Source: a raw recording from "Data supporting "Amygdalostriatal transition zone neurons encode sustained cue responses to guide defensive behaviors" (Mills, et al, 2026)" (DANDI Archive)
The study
The authors image or record neurons of the amygdalostriatal transition zone (ASt), a region between the amygdala and the tail of the striatum, in freely moving mice during a reward-tone and shock-tone task or contextual fear conditioning, to ask how these neurons represent threat and reward and how this relates to defensive behaviour.

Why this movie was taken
It is one of many sessions, collected to follow ASt activity in a fear-conditioned and an unconditioned (control) context. Here a male Drd2-Cre mouse (J904) is in the control context on day 4; Drd2-expressing neurons are imaged. A one-photon head-mounted Miniscope records a calcium indicator (not named) that brightens when a neuron is active. Left: fluorescence, mostly out-of-focus glow. Right: local change from each pixel's baseline, smoothed over 3 frames, diffuse background subtracted; active cells are bright spots, and paired light and dark edges are residual motion. The 59.57 s excerpt (178 frames, about 0.34 s apart, each averaging 5 raw frames) starts 155 s into the recording. The movie is motion-corrected; no bleaching correction was added. No stimuli are logged, the mouse's behaviour is not shown, and scale is not recorded. The clip was not chosen for its content and may be uneventful.

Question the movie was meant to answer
Which spots, if any, change in brightness while the mouse is in the control context, when, where and for how long?

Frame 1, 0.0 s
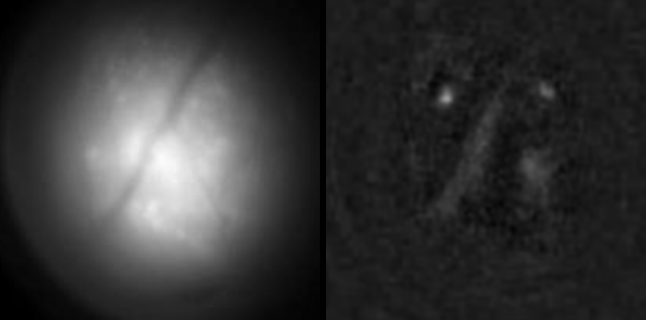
The Drd2-expressing neurons here belong to the ASt, a striatum-like region bordering the amygdala. From other striatal work, most are probably GABAergic spiny projection neurons (some cholinergic interneurons also express Drd2). Such cells are strongly hyperpolarised at rest and fire sparsely when excitatory inputs converge, while dopamine acting on Gi-coupled D2 receptors tends to lower their excitability. Spiking opens voltage-gated calcium channels and calcium binds the indicator, so each transient reports a burst of activity, outlasting it because calcium clearance and the indicator are slow. This session asks which neurons become active in a context not paired with shock.

The population is mostly quiet at the start, with two compact, soma-like spots above baseline on opposite sides of a large blood vessel. The stronger is probably a neuron in or just after a burst; the other is weaker. A broader, dim patch on the weaker cell's side could be out-of-focus cells or neuropil. The vessel crosses the tissue as a dark band because blood absorbs light and carries no indicator. Its faint brightening in the change signal is more likely altered blood volume, slight movement or background subtraction than neuronal firing. Bright tissue in the raw view reflects pooled indicator expression and resting fluorescence, not necessarily activity.

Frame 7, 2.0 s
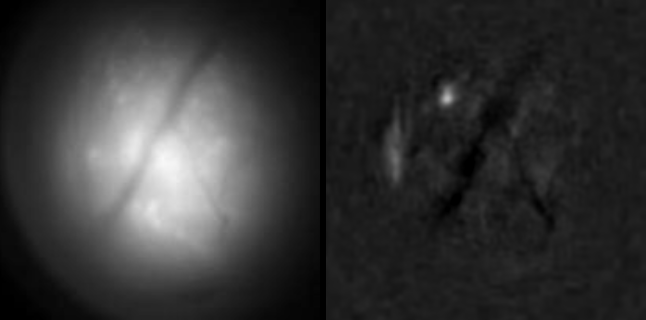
Activity probably passes between a few Drd2-expressing neurons rather than spreading through the population. The stronger cell fades until about 1.3 s, then brightens again to at least its starting level by 2.0 s, consistent with calcium clearing from one burst before another reloads the soma. The weaker cell across the vessel fades steadily from the start and is nearly gone by 2.0 s, while a separate spot just below it lights only around 1.0–1.3 s. Another compact spot, at the upper end of a thin side vessel, appears at 0.7 s, peaks around 1.0–1.3 s and is almost lost by 2.0 s; it could be a brief transient, but its neighbouring vessel changes too.

Both vessels go from faintly bright to dark against baseline, and the thin one looks sharper in the raw view. Tissue shifting in depth, or more blood absorbing light, would explain this, and a shift could also alter the cells' apparent brightness. The broad patch fades as well, so neuropil activity is less certain. A thin straight line appearing at 1.0 s is unlike a soma, but by 2.0 s a broader elongated patch has strengthened along it. That could be an active neuron near the field's edge, since gradient-index lenses of the kind usually implanted become strongly astigmatic off axis (PMC10838304); movement is the alternative.

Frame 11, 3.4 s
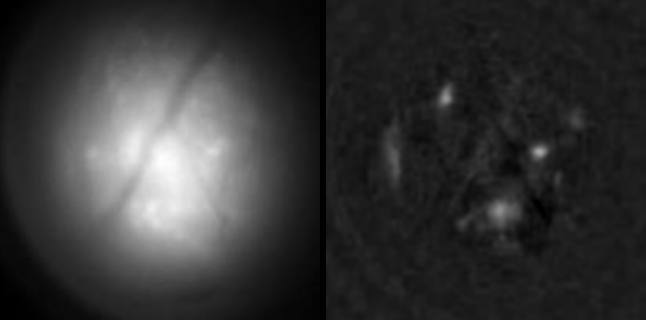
Several Drd2-expressing neurons are now active together, so the earlier idea of activity passing from one cell to another is weakened. Beyond the thin vessel, a compact soma-like spot appears at 3.0 s and brightens strongly by 3.4 s, when it also stands out in the raw view. This is probably the calcium rise of a new burst, its onset slightly blurred by smoothing. A fainter spot farther out at 3.4 s is less certain.

Between the vessels, a diffuse patch builds from 2.4 s and gains a brighter core by 3.0–3.4 s, with a small side extension. It probably comes from one or more deeper, scattered cells, or from neuropil. Shared excitatory input could recruit these sites together, but one overlap cannot show that.

The first cell fades only slowly after about 2.4 s, consistent with calcium clearance or some continued firing. The large vessel returns almost to baseline by 3.0 s, so its darkening was reversible; the compact cell's main rise comes afterward, making a shift of the whole tissue a less likely cause.

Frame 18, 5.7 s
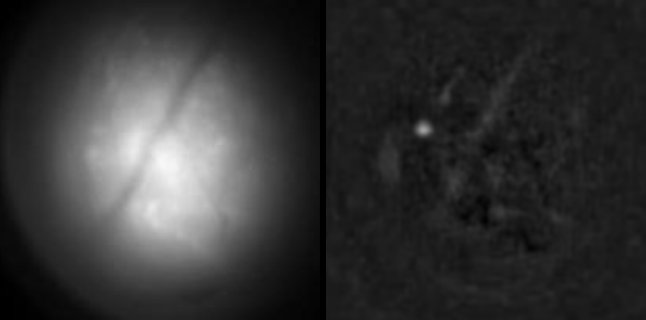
Activity is moving to a new Drd2-expressing neuron while the earlier overlapping group quietens. The compact cell beyond the thin vessel holds near its peak to 3.7 s, dims at 4.0 s and is almost gone by 4.7–5.0 s. This suggests a short burst followed by calcium clearance over about a second. The diffuse patch between the vessels weakens alongside it, and the first cell fades to a trace by 5.7 s.

On the first cell's side of the large vessel, a round, soma-like spot is absent at 4.7 s, faint at 5.0 s and strong by 5.4–5.7 s, probably a new burst. It arises as its neighbours decline, so a local brightening of the whole tissue is unlikely.

The large vessel brightens along its length from 4.0 s, peaks around 4.7–5.0 s, then fades, probably through reduced blood absorption or a depth shift. A weak spot beside it, where one lit at 1.0 s, is brightest at 4.0–4.4 s and already falling as the vessel peaks, so a small second event of that cell is possible. The elongated patch near the field's edge declines smoothly, with a time constant of about 3 s, while the vessel reverses direction. That fits calcium clearing from a neuron better than movement.

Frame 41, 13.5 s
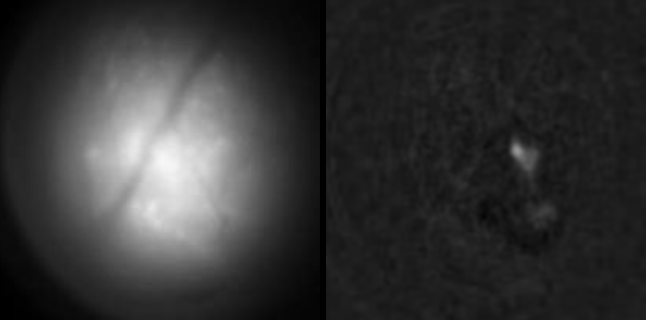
Drd2-expressing neurons keep firing in separate episodes, and one now repeats. The round cell dims from 5.7 to about 6.4 s, recovers at 7.1–7.4 s, is faint by 8.4 s and lost by 9.4 s, then is brighter than before in the same place at 10.8 s and nearly gone by 12.5 s. This suggests three bursts, about 1.5 and 3.5 s apart, each cleared with a time constant of roughly a second.

Both vessels darken reversibly at 8.4–9.4 s as the lens edge also changes, pointing to movement or a depth shift. The cell was already fading before that, at the same rate as after its later burst, so clearance is enough to explain the loss. Its last peak comes with the vessels near baseline, so renewed firing is the best explanation.

At 11.4–12.1 s a broad, angular patch lights up at the upper thin vessel. By 13.5 s its body has dimmed while one corner stands out as a compact spot, probably two overlapping cells at different depths with different timing. A weak spot farther down between the vessels, seen at 8.4–9.4 and 12.1 s, is less certain.

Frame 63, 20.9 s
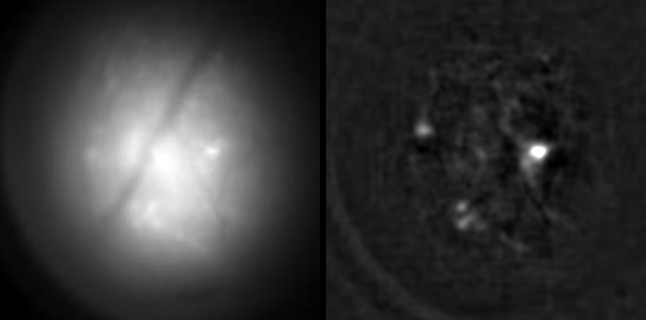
Activity among the Drd2-expressing neurons continues in short, scattered episodes, several in places already seen to fire, and ends with one of the strongest transients so far. The compact corner cell fades by about 14.5 s, but the angular patch brightens again at 15.1–15.8 s and its corner at 16.5–16.8 s, far more than the vessels do, which supports separate neighbouring cells. The site low between the vessels, active at 3.4 s, lights at 15.8 s and fades by 17.2 s; two small spots appear beyond the large vessel's upper end at 17.2–18.5 s.

At 19.2–19.5 s a compact cell beside the large vessel's lower end is bright, and the patch strengthens a third time. By 20.9 s that lower cell has dimmed while a spot appears below it. An intense soma now stands out at the patch's outer edge, also in the raw view, exactly where the compact cell beyond the thin vessel fired at 3.4 s. The same neuron has probably fired again, with a much larger calcium load.

Across the large vessel, the round cell rises at 19.9 s, peaks at 20.5 s and is fading by 20.9 s. The dark edge beside it then suggests some movement, but its return to the same place, with the same one-second decline, makes a fourth burst likelier.

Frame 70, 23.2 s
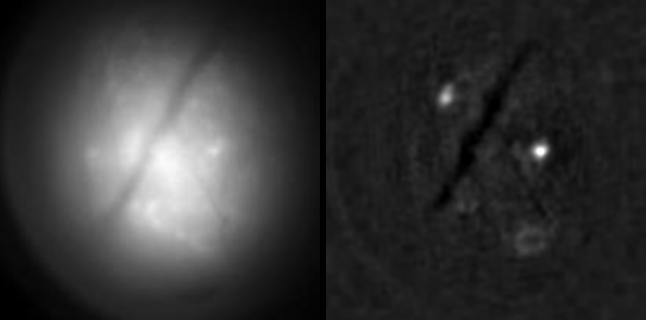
The strongly active Drd2-expressing neuron by the upper thin vessel fires for about a second and then clears calcium, while other cells fire more briefly around it. The change view is clipped while the soma is brightest; in the raw view it stays high from 20.9 s, gains a last increment at 21.9 s, and then falls by half by 23.2 s, a decay with a time constant of about 1.4 s. Clearance explains this without spiking beyond about 22 s. The soma persists after the lens edge and fine edge lines fade, further weakening movement as its cause.

The cell at the large vessel's lower end fires again, peaking at 21.5 s and falling to about a fifth of that by 22.9 s. Across the large vessel, the round cell's signal clears by about 22.2 s; the thin streak above it comes and goes with the movement. Above that, a soma appears at 21.2–21.5 s, dims by 22.9 s and is brighter at 23.2 s. It occupies the place of the first cell seen in the clip, so that neuron is probably active again, although the last rise coincides with vessel darkening.

Near the thin vessel's lower end, a faint patch becomes ring-like; being wider than the somata, it is probably a defocused cell or neuropil.

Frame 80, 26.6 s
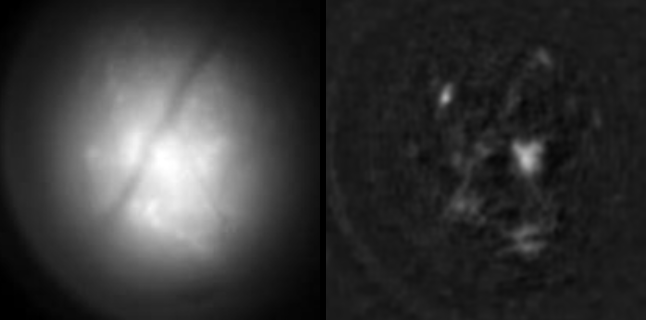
Firing passes through several Drd2-expressing neurons with overlapping but distinct timing. The first cell, doubtful at 23.2 s, becomes intense by 23.6–24.2 s, also in the raw view, then fades gradually to 26.6 s. It outlasts the vessel's darkening, which is gone by 24.9 s, so its rise now looks like the onset of a real burst, its strongest yet, followed by calcium clearance.

The strong cell by the thin vessel meanwhile falls to a trace by 24.9 s, completing its clearance. The cell at the large vessel's lower end is active a third time in exactly the same place: faint at 23.9 s, peaking near 24.9–25.2 s, and lost in a diffuse patch by 26.6 s. Its bursts, at about 19.2, 21.5 and 25 s, make it one of the most regularly returning cells so far. Thin lines leading from it at 24.9 s could be dendrites, but vessel edges are as likely.

The angular patch by the upper thin vessel builds from 25.2 s, before the lens edge reappears at 26.6 s. Movement alone is therefore a less likely cause than deeper cells or neuropil, and this is at least the fourth rise at the same site, though movement may alter the patch's final shape.

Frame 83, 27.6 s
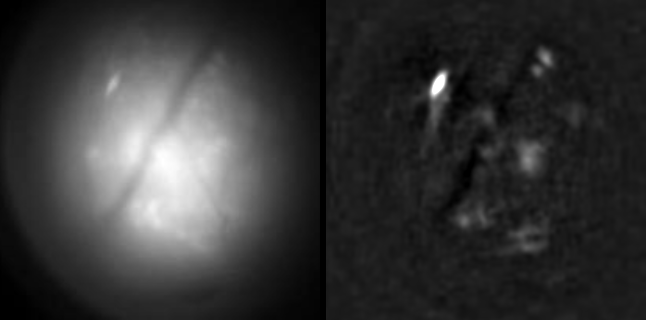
A Drd2-expressing neuron across the large vessel begins one of the strongest transients so far, right beside the first cell, which had been fading. Both somata are distinct at 26.9 s; by 27.3 s the older one is only a faint shoulder, while the newcomer is intense and also stands out in the raw view, staying so at 27.6 s. A single shifted cell is less likely, because the other active sites keep their places. The tapering tail that strengthens with the new soma is probably a proximal dendrite loading with calcium, though another process or a deeper cell could contribute.

A soma-like spot near the large vessel's upper end rises from faint at 26.6 s to clear at 26.9–27.3 s. It matches a site active at 18.2 s, so the same neuron has probably fired again. Its small companion at 27.6 s, and spots at the vessel's lower end, coincide with vessel darkening and are uncertain. Meanwhile the angular patch fades, consistent with calcium clearing from deeper cells or neuropil.

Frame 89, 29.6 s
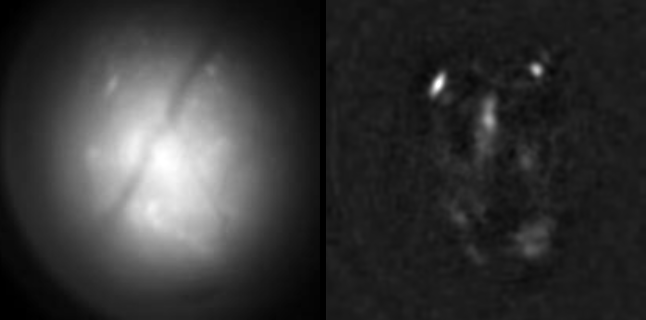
The brightest Drd2-expressing neuron, across the large vessel, is already clearing calcium, its presumed dendrite faster than its soma. The change view is clipped at this brightness, so the soma only seems to hold; in the raw view it peaks at 27.6 s and falls by about half by 29.6 s, a time constant of roughly 2.7 s. The tail drops to about a quarter by 28.6 s and is gone by 29.6 s. Thin processes have more membrane per volume and usually extrude calcium faster, which would fit. The tail could still belong to a deeper cell.

Near the large vessel's upper end, activity shifts between two adjacent somata: the first fades as its companion brightens from 27.9 s, dips slightly around 28.6–28.9 s, and is strong again at 29.6 s, also in the raw view. Because it outlasts the vessel's darkening, gone by about 29.3 s, the companion is now probably a separate firing neuron.

An elongated patch along the vessel's middle rises sharply to a peak near 28.3 s, while the vessel below it is dark, then fades by about a third to 29.3 s. A transient from a defocused cell or process at the vessel's edge is the likelier cause, though the vessel may add to it. The lower-end spot fades with the vessel change, so it stays uncertain, while the angular patch keeps clearing.

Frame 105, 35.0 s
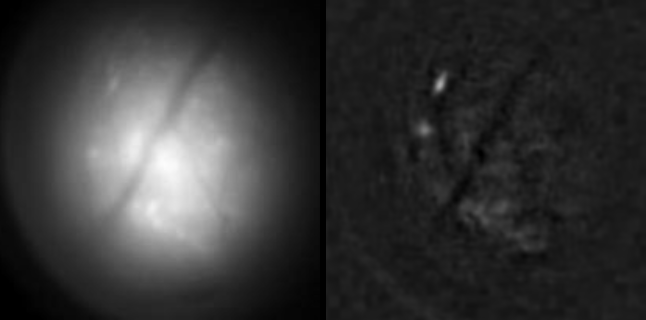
The brightest Drd2-expressing neuron, across the large vessel, probably fires again before a long, smooth clearance. In the raw view its soma more than doubles between 30.0 and 30.3–30.6 s, and a faint tail reappears below it, as if calcium had reloaded the soma and perhaps a dendrite; the tail is gone again by 31.3 s. The vessels brighten at the same moment, so a depth shift may slightly exaggerate this rise. The soma then falls without a break to about a quarter of its peak at 35.0 s, whichever way the vessels change, with a time constant of roughly 3 s, which fits calcium clearance with little further spiking.

The companion near the large vessel's upper end is fading fast by 30.6 s, ending its burst. The elongated patch partly revives at 30.0–30.3 s as the whole vessel brightens, then is gone by 32.0 s. Its earlier peak came before that brightening and was several times stronger, so a cell at the vessel's edge remains likelier, with the vessel adding to this second bump.

By 34.0 s the round cell below the bright one lights again in its usual place. It persists at 35.0 s while the large vessel turns from bright to dark, favouring another burst. The diffuse glow between the vessels remains ambiguous.

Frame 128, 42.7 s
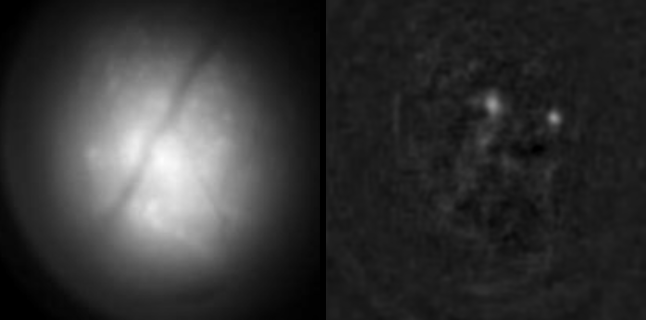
The Drd2-expressing neurons pass from scattered firing into a near-silent phase, then two become active together. The brightest cell takes until about 41.4 s to fade to a trace, but its whole decline since 30.6 s follows one exponential with a time constant of about 3 s. Clearance from an unusually large calcium load is therefore enough, without continued spiking. It is still slower than the round cell, which clears with a time constant near 1 s and is gone by 36.3 s; cells may differ in calcium buffering or indicator content.

At 36.3 s the soma at the large vessel's upper end fires for a third time, and the site low between the vessels, already active at 3.4 and 15.8 s, gives its strongest signal yet, peaking at 36.0 s. Both remain, dimmer, at 37.7 s after the lens edge has faded, which favours firing over movement.

The large vessel brightens at 39.0–40.0 s, probably from altered blood absorption or depth. By 42.4–42.7 s, one compact soma is bright beyond it. Another spot, at the vessel's edge near where the elongated patch lit at 28.3 s, has a faint trail along it; it is probably a neuron too, though the trail may be vascular. Shared input could recruit both, but their coincidence does not establish it.

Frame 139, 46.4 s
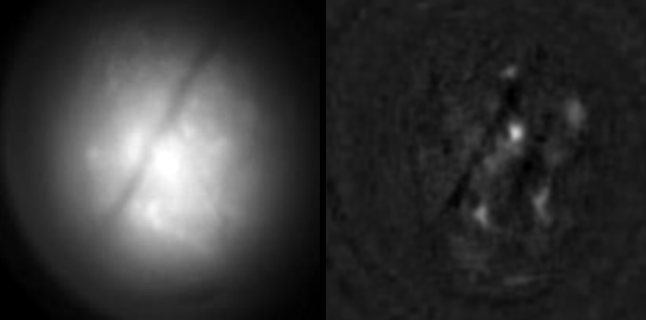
The Drd2-expressing neurons quieten after their brief joint activity, then several sites brighten almost at once. The compact cell beyond the large vessel is nearly lost by 43.4 s, a short burst followed by clearance. The cell at the vessel's edge lasts longer, dimming to a trace by 45.1 s. It fades even as the vessel brightens along its length, so their signals separate: the spot is probably a neuron, and the trail noted at 42.7 s now looks vascular.

At 45.8 s the field is almost silent except for a small spot at the corner cell's place by the upper thin vessel, probably a weak, brief event. By 46.4 s an intense soma appears beside the large vessel and also stands out in the raw view, which suggests strong calcium loading from a burst. It lies where a compact spot flashed at 1.0 s, so that spot was probably this neuron. Weaker sites join it at the lower ends of both vessels, at the upper vessel and farther out. Shared excitatory input could recruit them, but the tissue is shifting slightly sideways and vessel edges change at the same time, so movement may have produced or exaggerated the weaker ones.

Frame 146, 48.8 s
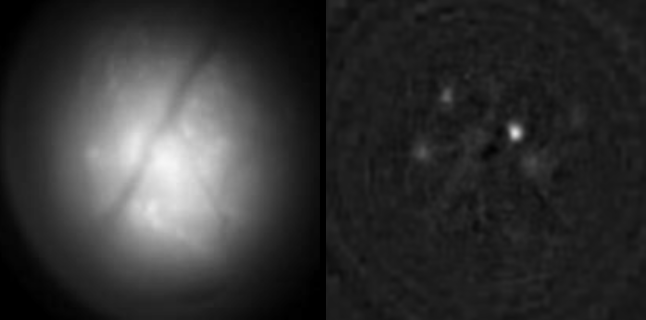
The Drd2-expressing neuron beside the large vessel sustains a strong burst, then its calcium begins to clear. Its soma brightens further to 47.1–47.8 s in the raw view and has lost about half its peak by 48.8 s. The signal remains in place as the vessel edges fade, so firing is much likelier than movement.

Across the large vessel, the first cell of the clip lights again: it is faint at 46.8 s, peaks near 47.1–47.5 s and declines to 48.8 s. It also outlasts the edge changes, so this is probably a weaker burst overlapping the other; shared input is possible but unproven.

Paired light and dark edges along the large vessel at 46.8–47.8 s confirm the sideways tissue movement. The lower thin-vessel site resolves into branching lines and vanishes with them, so it was probably vascular. The other lower site fades too and stays doubtful, while the outer patch lingers slightly longer, perhaps a defocused cell.

By 48.8 s, with the vessels nearly at baseline, two faint new spots may mark weak firing onsets.

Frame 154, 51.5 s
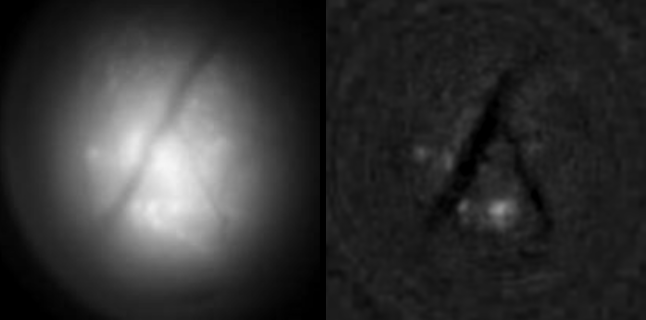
Firing passes between single Drd2-expressing neurons in quick succession, each burst lasting only a second or two. Of the two faint spots at 48.8 s, the one across the large vessel was a true onset: its soma is strong by 49.1–49.5 s, then declines to a trace by 51.5 s. It lies below the round cell and is a different neuron, not seen active before. A thin process reaching from it toward the vessel is gone by 50.1 s, before the soma clears, so it may be a dendrite extruding calcium faster, although it merges with vessel brightening. The spot by the upper thin vessel faded without growing.

Meanwhile the sustained cell beside the large vessel dims and is lost by 51.2 s, completing its clearance. The soma at that vessel's lower end, silent since about 26 s, is bright by 49.8 s, peaks around 50.1–50.5 s, also in the raw view, and is weak by 51.2 s, a fourth brief burst.

Both vessels then darken strongly without a sideways shift, through a depth change or more blood. The patch strengthening low between them lies at the site active at 3.4, 15.8 and 36 s, which favours renewed firing even though it appears with this change. The small spot at the vessel's edge remains uncertain.

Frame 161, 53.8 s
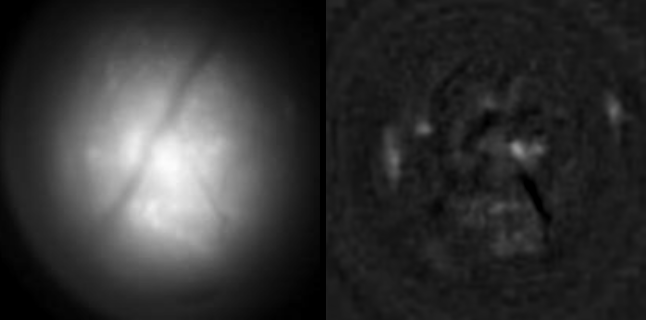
Firing among the Drd2-expressing neurons drops to one site, then resumes elsewhere. The patch low between the vessels peaks at 51.8 s and fades to a trace by 53.8 s. It weakens while both vessels are still very dark, so one or more neurons clearing calcium now looks likelier than a vessel effect. The small vessel-edge spot is lost by 52.2 s and remains doubtful.

Across the large vessel, the round cell lights once more in its usual place: absent at 52.5 s, bright by 53.2 s and dimming by 53.8 s. This is its sixth burst of the clip, again clearing with a time constant near one second. The angular patch site by the upper thin vessel strengthens from 53.5 s and gains a compact core at 53.8 s, at the corner cell's place, so that cell is probably firing again.

These rises accompany the large vessel's recovery, but the thin vessel stays dark, arguing for local blood changes or uneven tissue movement rather than a uniform depth shift. Elongated spots rise on opposite outer sides, one from 52.8 s where the early streak lay and the other from 53.5 s. Their different onsets, and the first one's return, favour neurons stretched by off-axis lens blur over movement.

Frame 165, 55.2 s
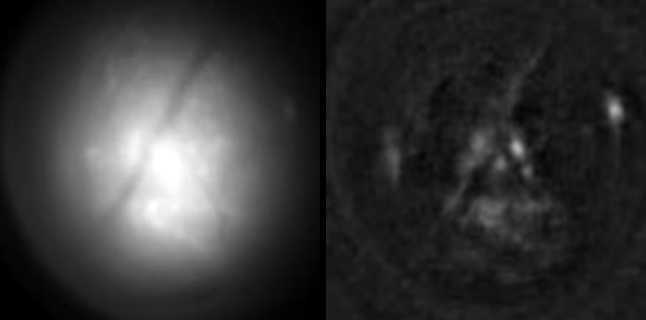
Several Drd2-expressing neurons now become active together as the brief burst across the large vessel ends, its soma fading to a trace by 54.5 s. At the upper thin vessel, the compact core brightens to 54.9–55.2 s while its side extension fades. These sites therefore follow different courses, supporting two overlapping cells rather than one angular structure. A smaller spot just below joins at 54.9 s and another between the vessels at 55.2 s; both may be new bursts, but they appear as the thin vessel recovers from darkening.

The elongated spot far beyond the thin vessel strengthens to about 54.5 s and then holds, also faintly in the raw view, while its counterpart on the opposite side dims slightly. Independent timing in fixed places makes an off-axis neuron likelier than the movement I left open.

Broad patches beside the large vessel and low between the vessels also build, and the central raw glow rises by 55.2 s. Pooled neuropil or deeper-cell activity could contribute, but the large vessel brightens too, so reduced blood absorption or a depth shift remains plausible.

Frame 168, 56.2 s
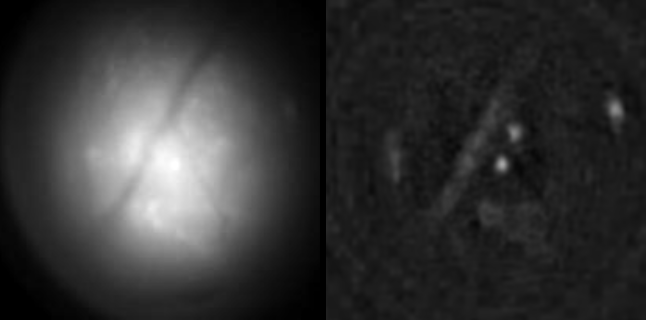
The Drd2-expressing population narrows from a broad rise to two distinct somata. The cell between the vessels, faint at 55.2 s, brightens in place through 55.5 s and is strong at 55.9–56.2 s, also in the raw view. It keeps strengthening as the surrounding glow falls, so this is probably a true burst.

At the upper thin vessel, the compact core fades while an adjacent soma just above it appears at 55.5 s, stands alone by 55.9 s and begins to dim by 56.2 s. It lies where the strong cell beside the large vessel fired from 46.4 s, so that neuron is probably active again, more weakly. The cell between the vessels stays put meanwhile, so one neuron taking over from another is likelier than one shifted cell. The small spot below the core is lost by about 55.9 s and remains doubtful.

The patch beside the large vessel merges into an even brightening along it, so it now looks vascular rather than neuropil. The low patch fades gradually, fitting either calcium clearance or a depth change. Both outer elongated sites persist, slightly dimmer.

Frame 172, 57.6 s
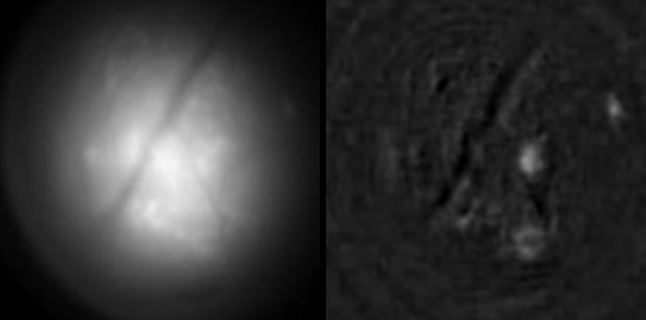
Two Drd2-expressing neurons finish their overlapping bursts as a familiar site by the thin vessel begins firing again. The soma between the vessels and the one by the upper thin vessel both dim at 56.5 s and are only traces by 56.9 s. Calcium clearance fits, but such a quick joint loss as the large vessel also falls from bright to dark means a depth shift may have hastened it.

The next site is barely visible at 56.9 s, clear at 57.2 s and stronger at 57.6 s, when it also brightens slightly in the raw view. It lies at the body of the angular patch that lit several times between 11 and 28 s, now without the bright corner. It is therefore probably the same slightly defocused neuron, distinct from the corner cell; its short extension could be a dendrite.

The ring near the thin vessel's lower end returns as the vessels darken. At its earlier appearance, however, it lasted from about 23 s to beyond 30 s through both dark and bright vessel phases, so a focus effect alone explains it poorly, and a slow, defocused source is at least as likely. The small spots at the large vessel's lower end pair with dark edges, pointing to movement. Both outer elongated sites fade, one almost completely.

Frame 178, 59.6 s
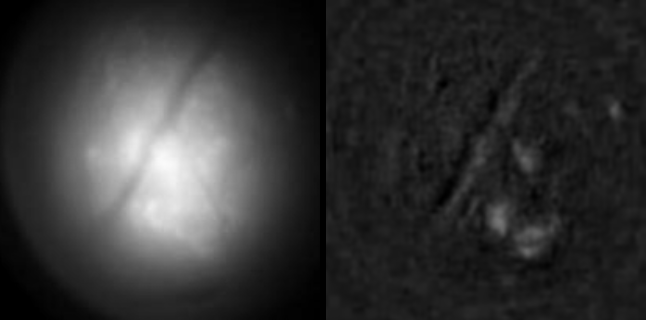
Activity among the Drd2-expressing neurons passes back to the site low between the vessels as the one by the thin vessel winds down. That earlier soma holds until 57.9 s and dims from 58.2 s, consistent with calcium clearing after a short burst. Its oblique remnant at 59.2–59.6 s could be an overlapping neighbour or process. The low site is barely detectable at 58.6 s, clear at 58.9 s and strong by 59.2–59.6 s, in the same place where it was active at 3.4, 15.8, 36 and 52 s, so this is probably another burst of the same cell or cells.

Farther out, a small soma-like spot rises from 57.9 s, peaks at 58.2–58.6 s and is nearly gone by 59.6 s, a weak, brief event, while the elongated outer site slowly dims.

The ring strengthens to about 58.9 s and persists as the thin vessel's darkening fades and the large vessel shifts towards bright, so a defocused active cell gains some further support over a focus effect. The curved line beside it is probably a vessel edge or process. The clip ends with scattered firing still under way.

